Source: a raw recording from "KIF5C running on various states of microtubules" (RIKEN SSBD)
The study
Cell-free experiments on how binding of kinesin-1 (KIF5C) affects the lattice spacing of GDP microtubules. Despite the project title, this clip is not a motility assay.

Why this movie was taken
It is one of four successive acquisitions of one field, not independent replicates, showing either microtubule speckles or monomeric KIF5C (K351) around washout of the motor. GDP microtubules are in a flow chamber. Grey is fluorescence in the kinesin channel (dye unknown); the microtubule channel is not shown. Imaging is probably TIRF (inferred). The file is labelled as during washout, but its clock puts it last, 22 min 18 s after the first acquisition began and just after the after-wash microtubule clip, so washing may already have taken place. Buffer-flow times, KIF5C concentration, nucleotide, protein source species and microtubule polarity are not known. There are 5 frames about 5 s apart (0 to 20.6 s), 50 ms exposures, 512 x 512 pixels, 0.06 µm per pixel (about 31 µm across). The stage visited other positions between frames and frames are not registered, so shifts of the whole field may not be real motion. Frames were smoothed slightly; contrast was set for this clip alone, so brightness cannot be compared with other clips. An empty final frame was removed.

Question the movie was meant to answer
What signal is present in the KIF5C channel at this stage of the washout experiment, how is it distributed, and does it change over about 20 s?

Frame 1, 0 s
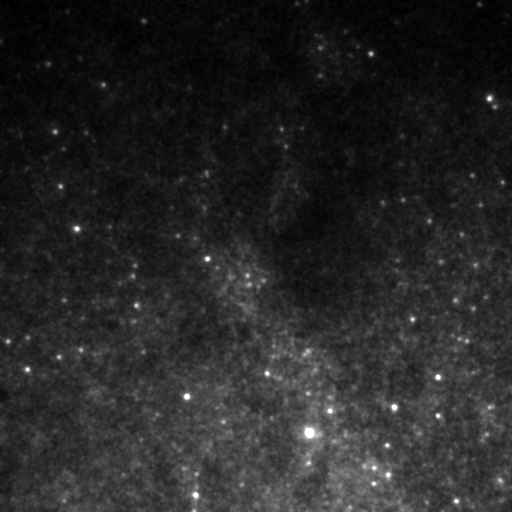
The system is a purified one: GDP microtubules in a flow chamber and K351, a single-headed KIF5C motor domain. Kinesin heads bind the outer microtubule wall and let go according to their nucleotide state, strongly with ATP or no nucleotide and weakly with ADP. A monomer lacks the partner head needed for hand-over-hand walking, so here it acts mainly as a ligand for the lattice. In other work, strongly bound kinesin-1 lengthens the GDP lattice by roughly 1 to 2% (about 1.6 Å per tubulin, PMC10022682). Speckles on the tubulin can serve as marks along the lattice, and washing the motor off tests whether its effect reverses.

At this stage, KIF5C does not visibly decorate any microtubule. In the before-wash clip of this same field the motor channel outlines several filaments, some hooked; along those paths no such line now rises above the haze. The signal sits instead in scattered puncta of very unequal brightness. Dim puncta may be one or a few motors, and the brightest probably aggregates. Many puncta, and the haze's broad patches, already lay at these places about 20 min earlier, so much of this is probably motor stuck to glass, with uneven illumination possibly adding to the gradient. The lost outlines fit motor washed off the lattice, but without the microtubule channel, loss or displacement of the filaments themselves is not excluded, and sparse binding could remain.

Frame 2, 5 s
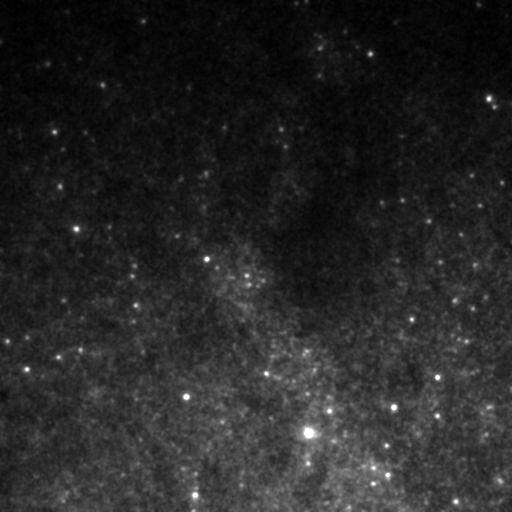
The remaining KIF5C is essentially immobile on this timescale. The recognisable puncta, from the brightest probable aggregate to the small cluster in the central haze, keep their places relative to one another and roughly their brightness. I see no clear arrival, loss or travel, and the tiny common offset is consistent with stage repositioning.

Motors cycling with ATP probably would not look like this: in other work, single kinesin-1 heads leave the lattice within about 20 ms at 1 mM ATP (PMC12005725). The persistent puncta are therefore more likely stuck to glass, aggregated, or held strongly on tubulin, for example without nucleotide. Without the microtubule channel these cannot be separated, and two 50 ms snapshots would miss brief binding between them.

The haze also keeps its patches, and its overall level holds within about 1%, so neither release nor bleaching is visible. Free motor alone would spread out within seconds, so the pattern probably reflects adsorbed protein, fixed background or uneven illumination.

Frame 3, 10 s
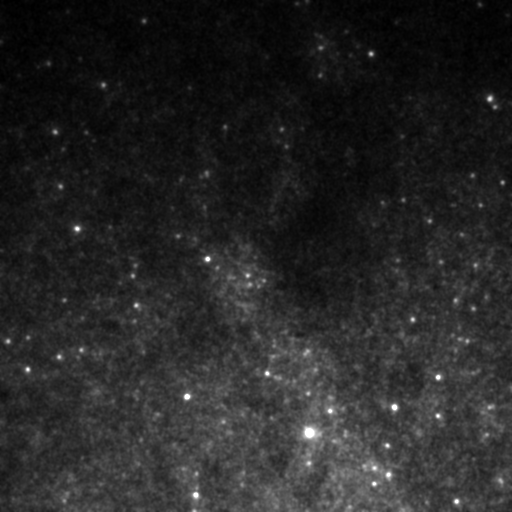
The KIF5C population has not visibly changed. The brightest probable aggregate, the central cluster and most of the dimmer puncta hold the same relative positions, and the whole pattern shifts by only about a pixel, as expected from stage return.

A third sighting tightens the limit on how fast this motor lets go. If the puncta had a mean dwell of about 10 s, well over half would have left since the first frame, yet none of about 110 followed puncta is lost. Their lifetimes are therefore probably much longer than this clip. This is what washing should leave behind: weakly held motor goes first, while aggregates, glass-stuck protein and any strongly bound heads remain. A few faint puncta look slightly dimmer, but by no more than noise, focus or bleaching could produce.

The haze keeps its broad patches, and most of its fine grain also recurs at the same places, as well matched after 10 s as after 5 s. The grain is therefore mainly material fixed to the surface, probably adsorbed motor. Brief visits by free motor could account only for the part that changes, which noise would also explain.

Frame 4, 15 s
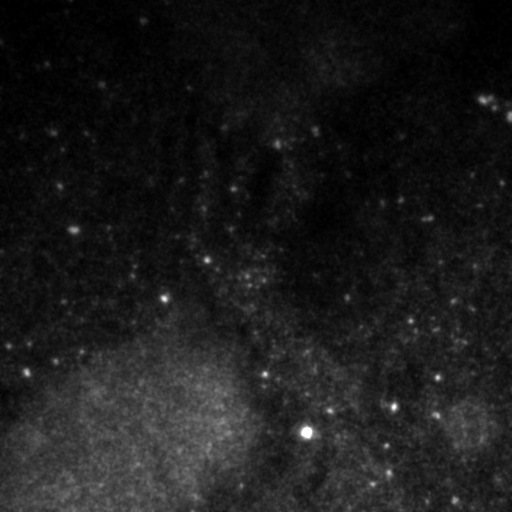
The KIF5C distribution has abruptly rearranged after three nearly unchanged frames. A broad, soft-edged cloud about 15 µm across now lies over one corner, with fainter diffuse patches near the far edge and on the opposite side. Over the rest of the field the haze falls evenly to about half, while puncta that persist blur and lose only about a fifth of their light. Several puncta have vanished, including a very bright one beneath the cloud and the small group near the far edge, while new ones appear elsewhere. The brightest probable aggregate and much of the central cluster stay within about 0.2 µm of their places.

Independent unbinding should have produced losses in earlier intervals, so this collective change suggests a disturbance, perhaps wash buffer thinning free or loosely held motor, shearing off aggregates and bringing in other material. Flow was not recorded, so that is a guess; a focus or TIRF-angle change would blur puncta and could also dim the haze. Losses are commonest under the diffuse patches, about half of the puncta there against about one in nine elsewhere, so some puncta may be hidden or locally out of focus instead of gone. New puncta could be relocated or arriving particles.

My earlier claim that puncta would probably outlast the clip may fail for this subset. No microtubule-like line appears, so this is not evidence of motor leaving the lattice.

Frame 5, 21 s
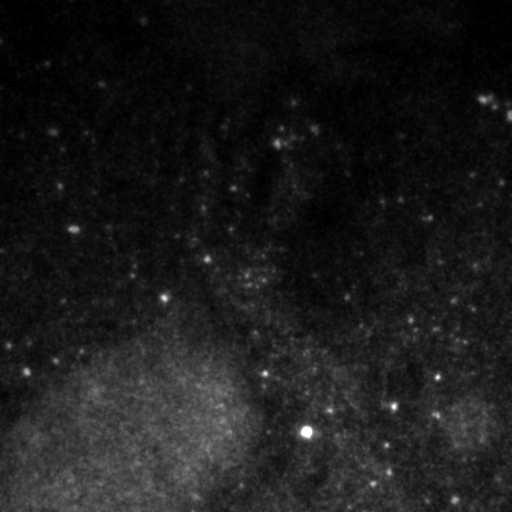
The KIF5C population has settled after the sudden rearrangement. The brightest probable aggregate, the central cluster and nearly all other puncta are where they were 5 s ago, the haze stays at its lowered level, and most puncta lost earlier have not returned, so the disturbance looks like a single step rather than ongoing release.

The large cloud also keeps its outline. Free motor would cross that distance in a second or so, which argues against dissolved K351. My suggestion that flow was carrying this material past the glass now looks unlikely; a lodged or settled clump fits better, though its composition is unknown.

The one local change lies near the upper centre, where diffuse haze thins to roughly half and two faint puncta show beside an existing cluster. One of them sits exactly where a punctum was seen from 0 to 10 s, before it nearly disappeared at 15 s, so it was probably hidden or blurred rather than detached, and some other losses may be of the same kind. The second has no earlier counterpart and may be a particle landing or coming into focus; with no later frame its dwell is unknown.

Throughout, no microtubule is visibly decorated. The clip shows mostly stationary residue plus one abrupt disturbance, and gives no unbinding rate for KIF5C on the lattice.

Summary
This purified system pairs GDP microtubules with K351, a single KIF5C head that grips the microtubule wall and releases it according to its nucleotide state. In other work, tightly bound kinesin-1 lengthens the GDP lattice slightly, and washout tests whether that reverses. Before washing, the motor channel outlines several filaments in this field; here the KIF5C signal forms no filament-like lines. From 0 to 10 s it is scattered puncta over patchy haze, with no clear arrival, loss or travel, and even the haze's fine grain mostly holds. Many puncta were already there about 20 min earlier, which suits glass-stuck motor or aggregates better than heads cycling with ATP. Between 10 and 15 s the pattern rearranges at once: a cloud about 15 µm across covers one corner, with fainter patches elsewhere, the remaining haze falls to about half, several puncta vanish, mostly bunched under these patches, and others appear. Flow, a lodged clump and some focus or illumination change are possible causes. By 21 s the new arrangement is nearly stable, apart from thinning haze near the upper centre, where one lost punctum returns and one new one appears. The clip records residue and one disturbance, not unbinding kinetics.

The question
Partly answered. The KIF5C-channel signal consists of sparse, unequal puncta and uneven haze, without visible microtubule decoration (all frames), unlike the before-wash clip. It is essentially unchanged for the first 10 s (0, 5 and 10 s), changes abruptly before 15 s, then largely holds (15 and 21 s). So the distribution does change over about 20 s, but in one step rather than by gradual release. The movie cannot show how much motor washing removed, because brightness is not comparable with other clips and the flow times are unknown. Nor can it show whether any puncta sit on microtubules, or whether all the filaments remain, since that channel is absent. It says nothing about lattice spacing.

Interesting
1. Some puncta move slightly while others hold. Between 10 and 15 s about a third of those that can be followed, including the brightest, shift roughly 0.1 to 0.4 µm mostly toward one side, and a few look elongated or double. They may be tethered particles pulled by flow; defocus could mimic this. Low confidence. Test: continuous imaging with fixed beads, a z-stack and recorded flow.

2. The cluster of fine puncta in the central haze largely survives the disturbance that removes brighter particles. Its main puncta lie about 0.5 to 1 µm to one side of a filament outlined there before washing, so firm adsorption to glass looks likelier than motor left on that microtubule, unless the filament has moved. Low to moderate confidence. Test: overlay the microtubule channel, then add ATP, which should release functional bound heads but not glass-stuck protein.

3. The cloud appears within 5 s and keeps its outline for the next 5 s, while the haze outside it halves evenly and persisting puncta dim much less. Dissolved K351 would disperse, so the cloud may be a protein clump, a surface deposit or a bubble-related artefact; the halving may be loss of loosely held motor or a changed TIRF depth. One punctum returns as a nearby patch thins, so such patches can probably hide puncta. Test: brightfield, z-stacks, FRAP and a motor-free wash.

